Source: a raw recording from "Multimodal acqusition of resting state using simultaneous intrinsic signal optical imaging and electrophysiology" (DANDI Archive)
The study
The sensorimotor cortex of two anesthetized squirrel monkeys was recorded at rest over 35 sessions, by imaging and a 32-channel linear electrode array at once, so that spontaneous blood-related fluctuations can be compared with local neural activity.

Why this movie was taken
It is one session of that collection, not chosen for what it shows, and may be uneventful. Adult male monkey W (6 years), array in motor/premotor cortex, no stimulus. Left: still reference photo of the surface vessels, repeated in every frame. Right: label-free reflectance change (dR/R) at 630 nm; mid-gray is no change, darker usually means more deoxygenated hemoglobin, brighter less. This is a slow, indirect sign of neural activity and does not resolve single cells. Harsh black-and-white speckle is likely glare, electrode or noise. Fixed contrast, -0.05% to +0.05%. Raw frames 282-601 of 1810, at 2 per second, averaged in pairs: 160 frames, 1 s apart, 0-159 s of the clip. The data were already processed, apparently filtered to slow fluctuations, then smoothed by 0.7 px; we corrected no motion. Scale not recorded; the view may be rotated or mirrored. The electrical recording is not shown.

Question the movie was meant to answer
Does reflectance change across the cortical surface and its vessels at rest, and if so where, when and in what pattern?

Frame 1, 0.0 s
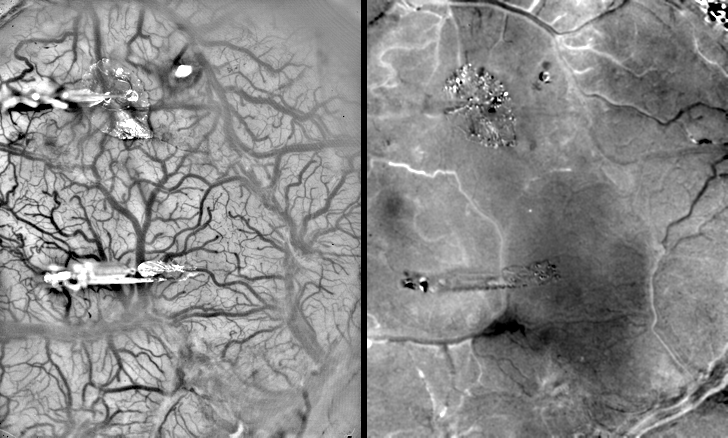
The frame shows the exposed sensorimotor cortex of an anesthetized squirrel monkey, a sheet of neurons and astrocytes fed by pial arteries that dive into a capillary bed and drained by veins that converge on large surface trunks, both visible in the reference photo. Neurons consume oxygen and, together with astrocytes, signal arterioles to dilate. In other cortical studies, inflow usually overshoots consumption, washing deoxyhemoglobin from capillaries and then from veins. At 630 nm deoxyhemoglobin absorbs far more than oxyhemoglobin, so reflectance mainly follows this balance, with some contribution from blood volume. With no stimulus, the recording probes how the balance drifts by itself. The field as a whole averages almost exactly zero, so dark and bright compare territories with one another; a change shared by the whole cortex would not show.

The cortex is already uneven. A broad territory beside the tip of the lower probe is darker than its surroundings, suggesting relatively more deoxyhemoglobin there, while tissue on the other side is near or slightly above zero except for a small dark focus beside a long vessel. That vessel is probably a vein, since it follows the branching tree into the transverse trunk; it is bright and so carries less deoxyhemoglobin, yet the trunk is darkest near their junction, perhaps where blood from the dark territory enters. Neighboring drainage territories therefore seem out of step. One frame cannot separate higher oxygen use from reduced inflow or vascular rhythm.

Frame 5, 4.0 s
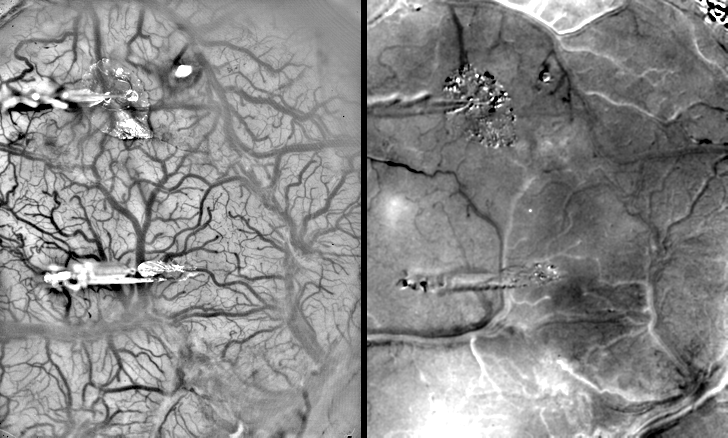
The cortex is reoxygenating in some drainage territories while venous blood from others becomes more deoxygenated. Beside the lower probe tip the dark territory stays deep until about 2 s, then shrinks by 4 s to a patch and nearby strips, and fine vessels crossing it turn bright. Tissue beyond the transverse trunk brightens strongly from about 1 to 2 s, as inflow outpacing oxygen use would produce, although falling blood volume could contribute. The small dark focus beside the long vein also flips to bright, by 2 to 3 s.

The long vein does the opposite: it fades by 1 s and is dark along its length by 3 to 4 s, although its adjacent tissue does not darken to match. It may be carrying blood from tissue upstream or from an earlier phase.

Where this vein meets its brighter neighbor, the two bloods seem to run side by side, a dark stream next to a bright one, into the trunk. Low-turbulence venous flow would keep them unmixed; slight brain movement can mimic paired edges, but here each stream matches its tributary. The dark junction begins to clear by 1 to 2 s, while the territory beside it is still at its darkest, so at least some of the better-oxygenated blood clearing it probably comes from elsewhere.

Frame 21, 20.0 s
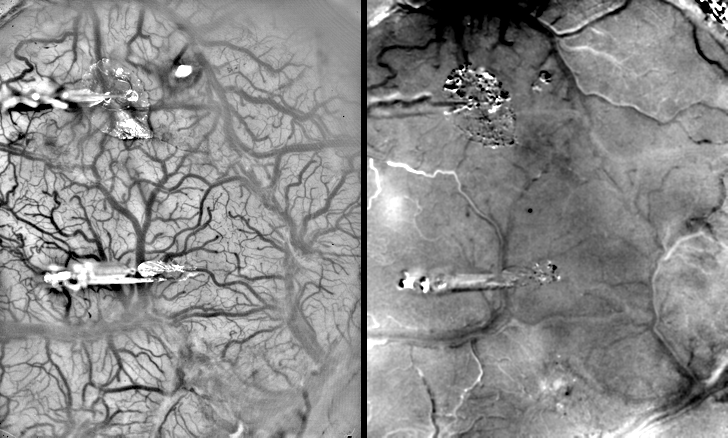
Each drainage territory passes through its own slow cycle of oxygenation. Tissue beyond the transverse trunk peaks near 4 to 5 s, apart from a deeper patch that stays saturated to about 10 s, and has lost most of its brightness by 20 s, as if an inflow surplus had ended. The dark territory beside the lower probe tip has recovered by about 8 to 9 s, yet its fine vessels turn from bright to dark by 12 to 13 s, perhaps still clearing earlier deoxygenated blood.

The trunk's edge facing the reoxygenated tissue is brightest around 12 to 15 s, after that tissue's peak, consistent with capillary washout reaching veins late. Its opposite side stays dark, fed by the now dark central vein, which supports unmixed streams. The long vein brightens again upstream between 15 and 20 s, roughly 20 s after its first bright phase, while its lower part and the stem are still dark, as expected if the change travels with the blood. This might be slow vasomotion, but filtering can make irregular drift look rhythmic.

Meanwhile, tissue and branches at the upper margin darken progressively from about 12 s, suggesting falling inflow, rising oxygen use or greater blood volume there. Across the field, a lateral tributary flushes bright from about 15 to 19 s while the tissue beside it is at its darkest; that tissue brightens only at 19 to 20 s, so here the vein changes first.

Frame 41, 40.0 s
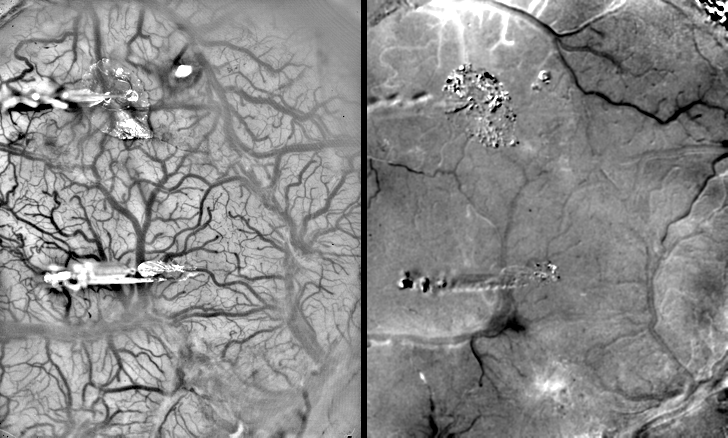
Oxygenation swings move through the cortex out of phase, and veins do not follow their tissue with one delay. Lateral tissue brightens strongly near 24 s, suggesting inflow beyond oxygen use, just as the lateral tributary loses its earlier bright phase and turns dark at 23 to 25 s. That tributary is bright again by 27 to 31 s, as its tissue fades, and dark by 37 to 40 s. A delay of several seconds would fit capillary washout reaching the vein, but because the tributary was bright both before and after the tissue, lag and lead cannot be told apart here.

Tissue between the lower probe tip and the lateral collecting vein darkens by 23 to 24 s, yet vessels crossing it stay brighter, probably still carrying earlier blood. It clears mostly by 30 s. The upper margin flips from dark to strongly bright between 28 and 34 s, so its earlier deoxygenation was reversible.

The long vein's bright phase moves downstream, reaching its lower part by about 23 s and the stem by 25 s and peaking there around 29 to 30 s, then the whole vein darkens by 40 s. The interval between its bright phases is therefore less certain than the 20 s I suggested. At 40 s a dark tributary from beyond the trunk joins a dark patch at the junction, again suggesting local drainage.

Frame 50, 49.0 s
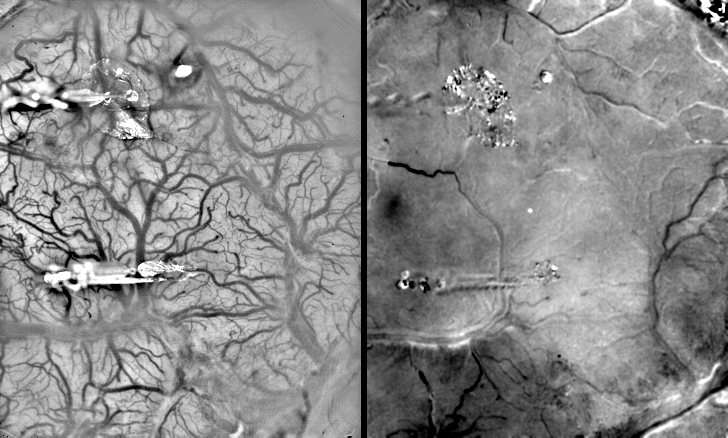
The cortex moves out of a quiet spell into a pattern partly opposite to the one it opened with. Tissue between the lower probe tip and the lateral collecting vein is slightly dark at 43 to 44 s, then brightens broadly by 48 to 49 s, as renewed inflow would produce. The junction loses its deoxygenated blood between 43 and 46 s, and parallel pale and dark bands then curve into the trunk while the tissue is nearly still, strengthening the case for unmixed streams.

Beyond the trunk, tissue darkens from about 44 s and its tributaries turn black by 46 to 48 s. The upper lateral vein and its territory do the opposite, going from dark to bright.

The long vein blackens upstream but is paler where the central tree's other arm joins, probably through dilution. A focal dark spot returns beside it within 1 to 2 s, at the site that was dark at the start and strongly bright near 22 s. A cortical site that swings both ways could have unstable local oxygen use or inflow, though artifact is not excluded. The lateral tributary has been dark since about 38 s, well before its tissue, while the collecting vein darkens together with that tissue from 46 to 49 s, so a venous lag is not universal.

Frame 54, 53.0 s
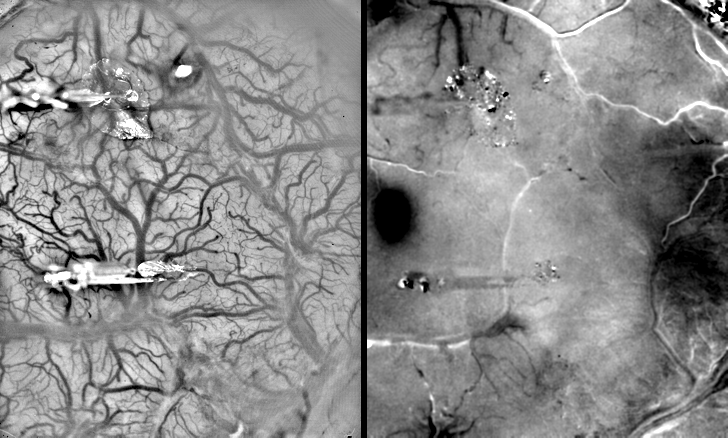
Better-oxygenated blood is entering several veins regardless of what the tissue beside them is doing. In the other arm of the central tree, a bright segment appears at the upstream bend by 51 s and extends down to the stem by 52 to 53 s, as expected of washed-out blood carried downstream. The long vein loses its dark blood by 52 s and turns bright upstream.

Lateral tissue darkens steeply to 53 s, suggesting oxygen use exceeding inflow or rising blood volume. Its tributary meanwhile brightens, stopping short of the still dark collecting vein, so that blood probably comes from upstream or an earlier phase. Tissue beyond the trunk recovers toward baseline, while a dark wedge re-forms at the junction.

The focal spot grows into a smooth oval by 51 s that exceeds the display range and then holds. Its seconds-long growth would suit a local deoxygenation or blood-volume response. Its flanks fade gradually, and the sharp outline comes from the contrast limit, so confinement is weak evidence against biology; the lack of any vessel pattern still leaves an optical artifact plausible.

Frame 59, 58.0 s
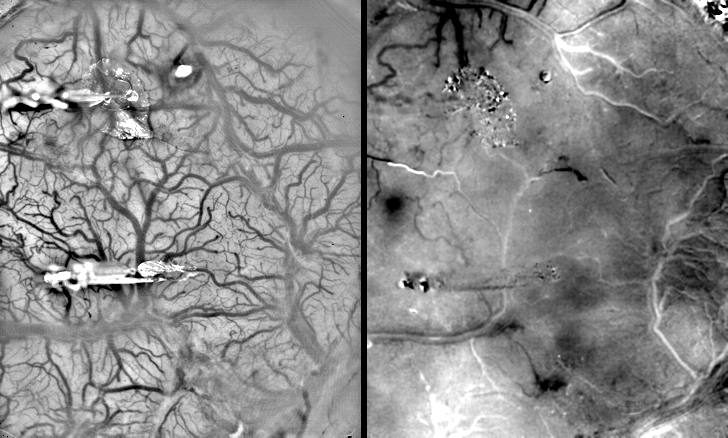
The focal oval behaves somewhat more like a real pocket of deoxygenated blood. It holds until about 55 s, then shrinks to a small core by 58 s, while a winding fine vessel beside it darkens from 55 s on. That is what venous drainage of the pocket would look like, but the link is not firm: when the same site was dark at the start, this vessel was pale. Its cause, locally raised oxygen use or a brief inflow deficit, remains unresolved. In mouse cortex, a stalled capillary can leave a hypoxic pocket for seconds to minutes, but only about 45 micrometers wide [PMC12340613]; this oval is as wide as the trunk vein, so one capillary could not account for it.

Lateral tissue is darkest near 54 to 55 s and then recovers, leaving pale veins across it. Tissue beyond the trunk brightens steeply from 55 s, and one of its tributaries flips from dark to bright almost together with it, so washout there has little venous lag. A neighboring tributary stays dark, running from a growing dark patch to the junction wedge, which again supports local drainage.

The long vein's better-oxygenated blood reaches the central stem by about 54 to 55 s, alongside that of the other arm. In the other arm, a black segment forms upstream of the bright one, probably the next, deoxygenated phase arriving. Tissue beyond the lower probe tip darkens in patches.

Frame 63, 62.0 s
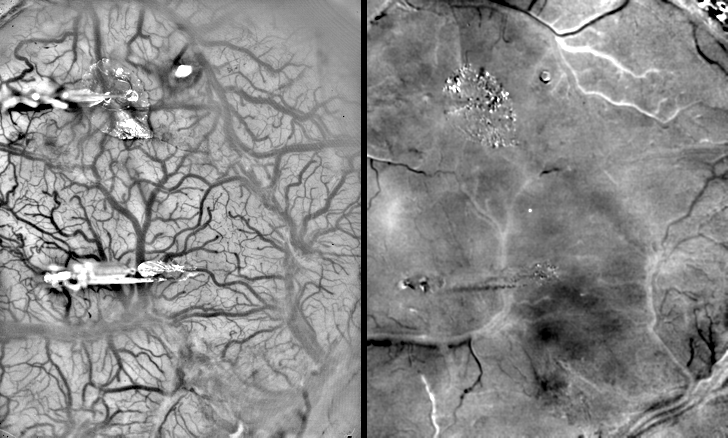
The pocket beside the long vein rebounds: its last deoxygenated core is gone by 60 s, and the same tissue is brighter than baseline by 61 to 62 s. An inflow overshoot after transient deoxygenation could produce this, though the filtering can also exaggerate rebounds. The long vein loses its bright phase as the pocket clears and is dark by 62 s, perhaps carrying the deoxygenated blood away.

Beyond the trunk, tissue falls back toward baseline. One tributary darkens by 60 to 61 s and the trunk edge it joins turns black downstream, while its neighbor stays bright, again supporting separate streams.

Lateral tissue reoxygenates as its tributary turns dark, the venous lag returning. Tissue beyond the lower probe tip deoxygenates further, yet vessels crossing it stay pale and the junction clears, so that wedge does not simply follow this territory.

I suggested dark blood was arriving in the central arm; instead, its segment shortens from upstream and the stem stays bright.

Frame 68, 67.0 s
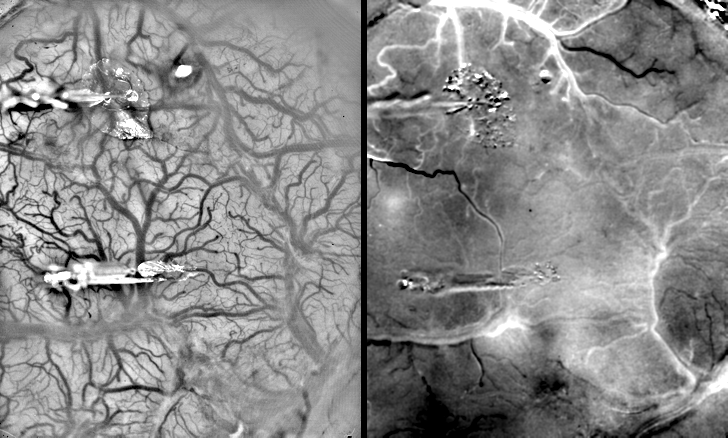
The central veins now show deoxygenated blood travelling downstream. In the long vein, darkness is mostly confined upstream at 62 s, reaches the fork by 64 s and continues into the stem by 65 to 66 s as a thin dark core with pale streams beside it, fed by pale side twigs. The other arm's dark segment fades in place.

Beyond the lower probe tip, tissue reoxygenates from 63 s, its dark core fading last. The junction brightens before this tissue has cleared, so its early oxygenated blood probably comes from elsewhere. Across the trunk, distant tissue deoxygenates steeply from 63 to 64 s, and its bright tributary soon turns dark.

Upper-margin veins brighten together, suggesting shared inflow, while two branches of the upper lateral vein lose their bright phase and one turns black. Lateral tissue darkens again as its collecting vein brightens. Opposite changes like these do not rule out a systemic cause: each frame's average is held near zero, and removing a shared signal can by itself create opposite phases, as shown for brain imaging signals [PMC4923135]. Streaks appearing along both probes also suggest slight motion contributes to paired edges.

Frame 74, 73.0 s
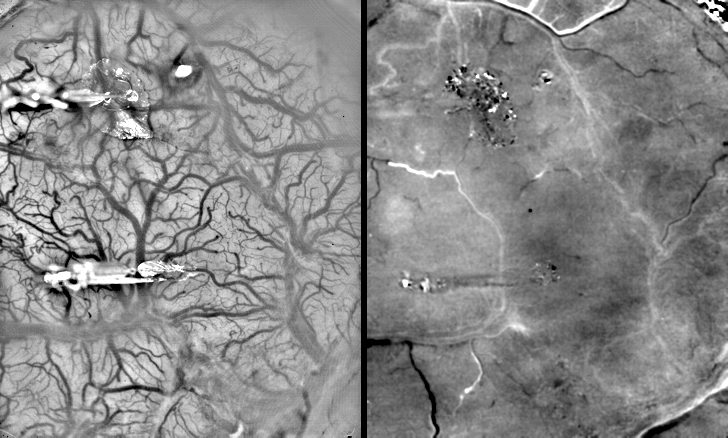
The cortical tissue is settling toward baseline while several large veins still carry strong, opposite oxygenation phases. Tissue beyond the trunk and the lateral territory both recover from deoxygenation by 72 to 73 s, while tissue past the lower probe tip loses its surplus and darkens slightly.

Beyond the trunk, two neighboring tributaries diverge. One brightens from its distal end at 68 s to its junction by 70 s, as expected of washed-out blood moving downstream. The other blackens toward the trunk by 70 s and stays black after its tissue recovers, consistent with delayed venous drainage.

The long vein flips from black to bright within about three seconds, but its downstream part pales first, while the upstream part stays dark until 70 s. Simple transit of one dark bolus, which I proposed earlier, does not explain this; paler blood from side branches probably diluted it.

The collecting vein fades as one lateral tributary darkens. Probe streaks also weaken, so motion may have exaggerated some earlier edges.

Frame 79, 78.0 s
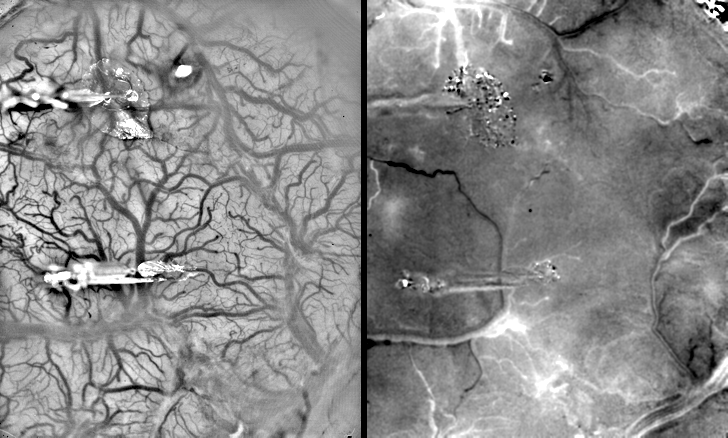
The cortex swings again into opposing phases, split roughly along the transverse trunk. On the long vein's side, tissue around the lower probe darkens steadily from 75 s, suggesting oxygen use exceeding inflow or rising blood volume, while beyond the trunk distal tissue and its fine vessels brighten strongly by 77 to 78 s, as an inflow surplus would produce. The junction brightens as this begins, and better-oxygenated blood then lines the trunk's facing edge, with darker blood opposite.

The long vein flips from bright to black almost at once along its length, within about half a second near 75 s, and the stem follows some 2 s later. A darkened side branch joins it at its bend as this happens. Near-simultaneous change over the whole vein is not the slow passage of one bolus; several side branches changing together would produce it. Beyond the trunk, the two neighboring tributaries swap phases, and the black one clears from its trunk end first, so simple upstream-to-downstream transit fails there too.

Upper-margin vessels and tissue brighten together, with little lag, while a nearby large vein blackens. Lateral tributaries brighten although adjacent tissue darkens, probably carrying blood from elsewhere or an earlier phase. Probe streaks return, so motion may sharpen some edges.

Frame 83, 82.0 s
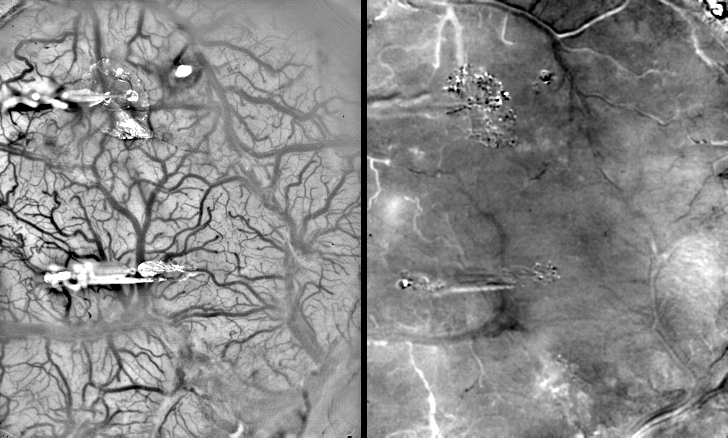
The cortex reverses phase again, and the long vein now passes its deoxygenated blood on in flow order. Its upstream part is still black at 81 s but almost clear by 82 s, while a diffuse dark stretch remains in the stem. The junction loses its oxygenated blood by 80 s and fills with a dark wedge by 82 s. Transit of that blood probably contributes, but the wedge also spreads toward the opposite bank, so other tributaries may feed it.

Around the lower probe, tissue recovers toward baseline and fine winding vessels turn pale. Beyond the trunk, the inflow surplus fades, yet one tributary stays strongly bright and its dark neighbor keeps clearing from the trunk end, perhaps through paler side-branch blood.

Lateral tissue flips from dark to bright between 79 and 81 s, as renewed inflow would produce, while its tributaries lose their oxygenated phase, tissue and veins again being out of step. At the upper margin, tissue darkens as the large black vein brightens.

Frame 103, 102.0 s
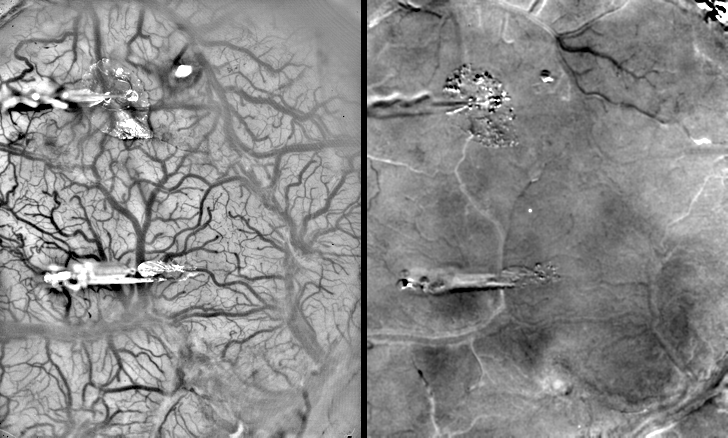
The central veins carry successive oxygenated and deoxygenated phases into the trunk, but not all from the same source. At 85 s the long vein is bright upstream while the junction wedge is at its darkest. That brighter blood reaches the lower vein by about 86 s and lifts the stem only slightly by 88 s. A dark phase then appears in the stem and lower vein from 90 s, with dark side twigs converging on them, before the upstream vein loses its surplus near 96 s. By 102 s a pale stream runs through the stem and junction along the trunk, arriving mainly from a side branch that joins the long vein at its bend. The vein's bright phases since 53 s have been roughly 13 to 18 s apart, resembling loose vasomotion more than a clock; because the recording keeps mainly cycles slower than about 10 s, filtered drift could look the same.

Beyond the trunk, one tributary darkens distally by 85 s while its trunk end stays bright, so here washout does follow flow. Tissue by the lower probe tip reoxygenates by 89 s, then fades; dark patches flank the trunk by 102 s, and tissue around the lateral collecting vein darkens, as falling inflow or rising oxygen use would produce. The upper lateral branches turn from bright to black.

From about 95 s, most clearly at 99 s, relief-like edges outline nearly all vessels, a sign of motion, so I would treat the unmixed-streams reading more cautiously here.

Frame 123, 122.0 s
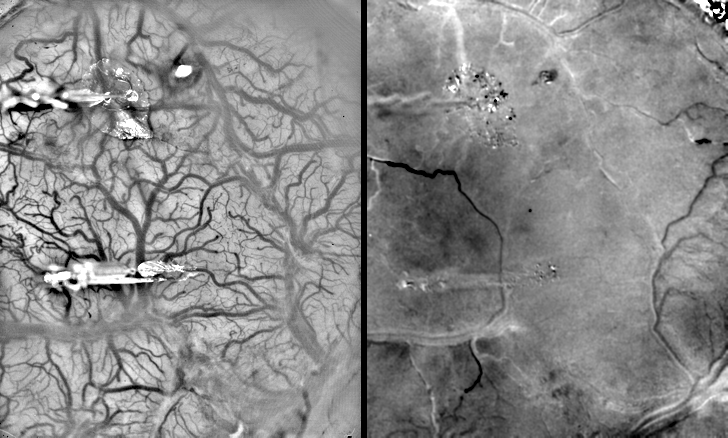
The veins and the tissue around them keep cycling out of step, and beyond the trunk the vein now changes first. Tissue there brightens strongly by 109 s, as surplus inflow would produce. Yet its tributary is already bright at 105 s and dark by 115 s while the tissue is still pale, so this blood probably comes from elsewhere or an earlier phase.

From 115 to 119 s, that tributary's deoxygenated blood hugs the near bank of the trunk while paler blood from the long vein runs opposite. The probe outlines are quieter than at 102 s, which restores some confidence in unmixed streams.

A focal deoxygenated pocket again forms beside the long vein by 112 s, darkens by 115 s and is gone by 119 s. The vein is bright during it, then black down to the stem by 122 s, as after the earlier pocket. Delayed drainage is plausible, although the surrounding tissue has also darkened broadly. Upper-margin vessels, blackest near 105 to 112 s, reoxygenate.

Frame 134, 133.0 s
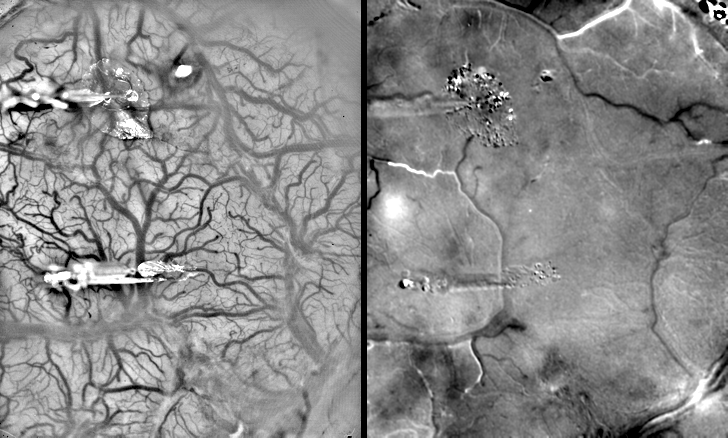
The focal pocket beside the long vein deoxygenates yet again, and this time weakens my idea that it drains into that vein. It darkens from 122 s, is deepest near 126 s, faint by 129 s and strongly bright by 131 to 133 s, which could be an inflow overshoot, although the site was equally bright near 22 and 85 s without a dark phase just before. Meanwhile the long vein, black at 124 s, is bright by 129 s and stays so, and the winding vessel beside the pocket is pale while the pocket is dark. Recurrence at one site fits a local vascular unit with its own fluctuating supply, though a fixed optical contribution remains possible.

The long vein pales about 1 s earlier in its lower part than upstream, again implicating side branches. From 131 s a side branch joining it at the bend turns dark, and by 133 s its dark stream runs beside the still bright core of the long vein, showing directly how a branch resets the blood downstream. The oxygenated stream lines the trunk until darker blood fills the junction by 133 s. Beyond the trunk, tissue turns darkest near 130 to 131 s and largely recovers within two seconds, as its tributary brightens with little lag. Upper-margin veins flush bright around 124 to 128 s, then fade while one branch stays bright and the upper lateral vein blackens.

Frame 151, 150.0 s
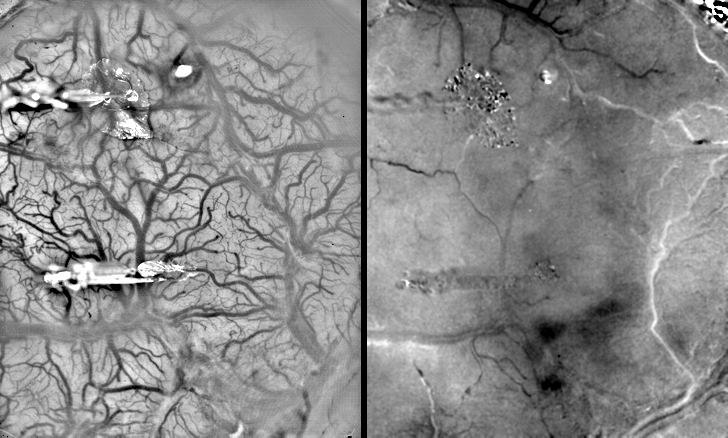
The central veins pass a whole oxygenation cycle into the trunk, its dark half in flow order. The side branch at the long vein's bend is blackest at 135 to 136 s, keeping the lower vein dim although the vein above the bend stays bright; as the branch recovers by 140 s, the lower vein brightens. The junction's deoxygenated wedge clears by 139 s, and paler blood fills both arms and the stem by 142 to 144 s, then lines the trunk. The long vein then turns dark from upstream down, at about 144 s above, 146 s below and 149 s in the stem, so by 147 s it is black upstream while its stem is still pale.

Beyond the trunk, tissue and tributaries brighten together by 136 s, as surplus inflow would produce, then darken by 142 s.

The focal pocket deoxygenates once more, from 137 to 147 s and deepest at 140 s. The winding vessel beside it is already dark at 136 s, so drainage from the pocket cannot be its only cause. The long vein blackens as the pocket clears, unlike last time, leaving that link unsettled.

The lateral collecting vein brightens while adjacent tissue is dark, before that tissue recovers by 150 s, so its blood probably comes from elsewhere. New dark foci and a band appear near the junction by 150 s, suggesting abrupt local deoxygenation or blood-volume rise.

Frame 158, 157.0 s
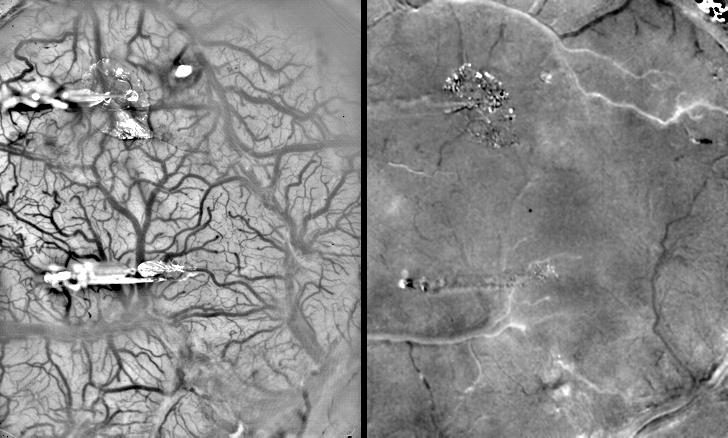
The deoxygenated foci near the junction resolve, and better-oxygenated blood replaces them. The foci and band deepen and spread until 152 s, then fade together; the junction focus is gone by about 156 s, while the deeper one beyond the trunk shrinks beside a patch brighter than baseline. Small veins at the junction brighten from 154 s and feed a bright stream along the trunk by 157 s, and a fine vessel beside the shrinking focus brightens too. Renewed inflow washing out deoxyhemoglobin would explain this, though falling blood volume could contribute.

The lateral collecting vein loses its bright phase after 152 s and is dark by 156 s, just after its tissue passes its own bright peak. That tissue's last dark phase ended near 147 s and was deepest near 139 s, so blood from it would have to arrive 8 s or more late; blood from elsewhere is as likely.

At the upper margin, the large black vein brightens from 154 s, followed by most branches, although one stays dark. The long vein pales by about 152 s and the stem nearer 154 s, roughly in flow order. Beyond the trunk, one tributary darkens while distal tissue recovers, again out of step.

